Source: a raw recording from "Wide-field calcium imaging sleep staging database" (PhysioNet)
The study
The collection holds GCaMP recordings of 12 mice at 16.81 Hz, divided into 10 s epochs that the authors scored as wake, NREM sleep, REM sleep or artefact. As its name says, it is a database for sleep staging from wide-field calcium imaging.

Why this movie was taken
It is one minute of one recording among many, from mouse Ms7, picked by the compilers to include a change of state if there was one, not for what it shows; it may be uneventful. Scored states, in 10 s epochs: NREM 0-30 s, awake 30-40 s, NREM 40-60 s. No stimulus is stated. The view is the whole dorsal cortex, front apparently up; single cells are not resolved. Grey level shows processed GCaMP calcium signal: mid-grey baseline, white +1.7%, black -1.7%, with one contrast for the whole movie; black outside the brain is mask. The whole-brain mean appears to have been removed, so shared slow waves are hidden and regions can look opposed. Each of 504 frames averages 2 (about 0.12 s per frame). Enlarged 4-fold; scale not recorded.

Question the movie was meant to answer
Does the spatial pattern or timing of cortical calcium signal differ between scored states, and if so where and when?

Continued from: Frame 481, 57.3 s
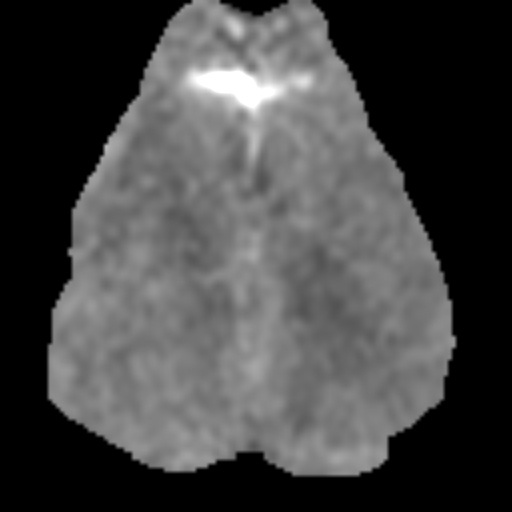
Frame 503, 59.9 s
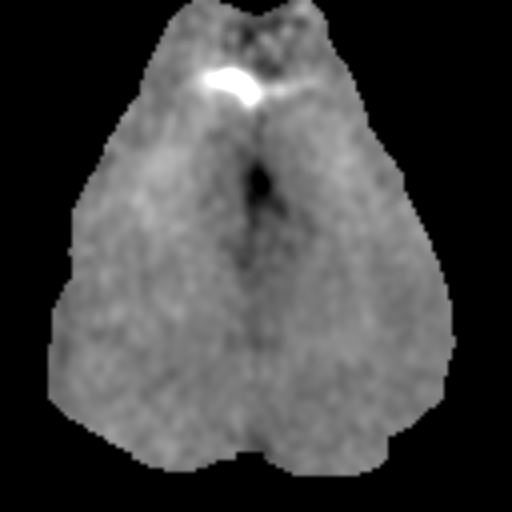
The cortex, still scored as NREM, ends the minute with brief activations that shift between areas, then evens out. A weak posterior medial excess at 57.7-57.9 s, with motor cortex low, fades by 58.1 s. Posterior somatosensory cortex of one hemisphere is raised by 58.5 s, and medial motor cortex on both sides peaks just after, at 58.6 s, while parietal cortex of the other hemisphere is already low. By 59.0 s parietal cortex is low on both sides, still deeper there, between raised motor and visual areas; that hemisphere then brightens near the parietal-visual border at 59.3-59.4 s. At 59.9 s only a medial deficit and slight lateral excess remain. Active phases probably give way to silent ones area by area, with callosal or thalamic links coordinating the sides only partly.

The sinus darkening grows backward and into a side branch from 57.6 s onward while the frontal vein stays bright, which suggests slow blood-volume change. For about 0.2 s near 59.0 s, though, one frontolateral edge of the brain shows a bright and dark streak, more like movement than cortical activity, so a small twitch is possible then.

Across this minute, the strongest posterior activations fell within scored NREM or at its border with wake, while scored wake held the largest matched motor rise. One 10 s awakening cannot establish a general state difference.

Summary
The mouse cortex pools calcium signals from many neurons, which callosal and thalamic links probably coordinate. In other work, NREM neurons alternate between active and silent phases, and arousal inputs suppress this rhythm on waking.

In scored NREM (0-30 s), posterior somatosensory and parietal areas activated repeatedly on both sides, often while motor cortex was low (2.4, 5.7, 11.4, 21.2, 23.4, 25.4, 28.4 and 28.9 s). These areas typically dipped about half a second before they rose. Motor cortex dipped at 3.3 s and took its own active turns at 15.1, 17.7 and 20.6 s. Medial deficits followed some activations, as at 27.2 s.

In the epoch scored awake (30-40 s), posterior rises were weaker (30.2 and 36.6 s), but motor cortex made the largest matched rise of the minute at 33.7 s. A strong posterior activation came at 40.0 s, as scoring returned to NREM, and others at 43.2, 49.6-50.0 and 55.8 s. Motor turns came at 46.5, 53.4, 54.9-55.4 and 58.6 s. By 59.9 s only a medial deficit and slight lateral excess remained.

Because the brain-wide mean was removed, these are relative differences, and a low region need not have been silent.

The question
Partly, and weakly. Averaged over both sides, posterior activations in scored NREM often reached 0.6-0.9%, whereas those within scored wake stayed at or below about 0.5% until the 40.0 s boundary. Posterior fluctuation was also lowest in the wake epoch. Motor fluctuation was not: it lay within the NREM range, and the 33.7 s motor rise was the largest. In other work too, motor cortex is relatively more active in wake and somatosensory cortex in NREM (PMC9653484). The areas overlapped, so the difference was one of balance and strength, not a new map.

Timing showed no clear difference: individual rises and falls took roughly 0.2-0.6 s in both states. The posterior difference may not generalise. In two other minutes from this mouse and one from another, posterior swings were not consistently larger in NREM than in wake. Mean removal hides shared slow waves, vessel signals intrude, and one awakening cannot establish a state effect.

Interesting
1. One hemisphere sometimes dipped largely alone before both activated (24.8-25.4 s and 48.8-49.6 s), and the same hemisphere led the rise by roughly 0.1-0.2 s at 5.6 and 42.9 s; other rises were nearly simultaneous (28.4 s). Active and silent phases may start locally before the other side is recruited. In people, slow waves cross between hemispheres less often after the corpus callosum is cut (PMC7363462). Confidence is low to moderate. Measuring lags across many events with faster imaging and the mean retained, then silencing callosal input, would test this.

2. Deficits passed from motor to parietal cortex at 22.0-22.5 and 56.8-57.3 s, but spanned both almost together at 27.2 s. Across the minute, parietal swings tended to follow motor swings of the same direction by about 0.7 s, which seems slow for one travelling wave, and other recordings did not show this order consistently. In anaesthetised mice, slow waves start in several sensory areas and travel both ways (PMC5401891). Confidence is low, since mean removal can imitate travel. Wave-direction analysis of unsubtracted data with laminar recordings would test it.

3. On average the frontal vein was dark as posterior areas peaked and bright about half a second later, on top of changes lasting seconds. The fast part may be a shadow of the hidden brain-wide wave: subtracting a shared rise, then a shared fall, would make a vessel without indicator look dark, then bright. Venous blood volume, which swings widely in NREM in other work (PMC7758068), or brain movement may add to it. Confidence is high that the signal belongs to vessels, low about its cause. Unsubtracted data, simultaneous reflectance imaging, calcium-independent fluorescence, motion tracking and EMG could separate these.

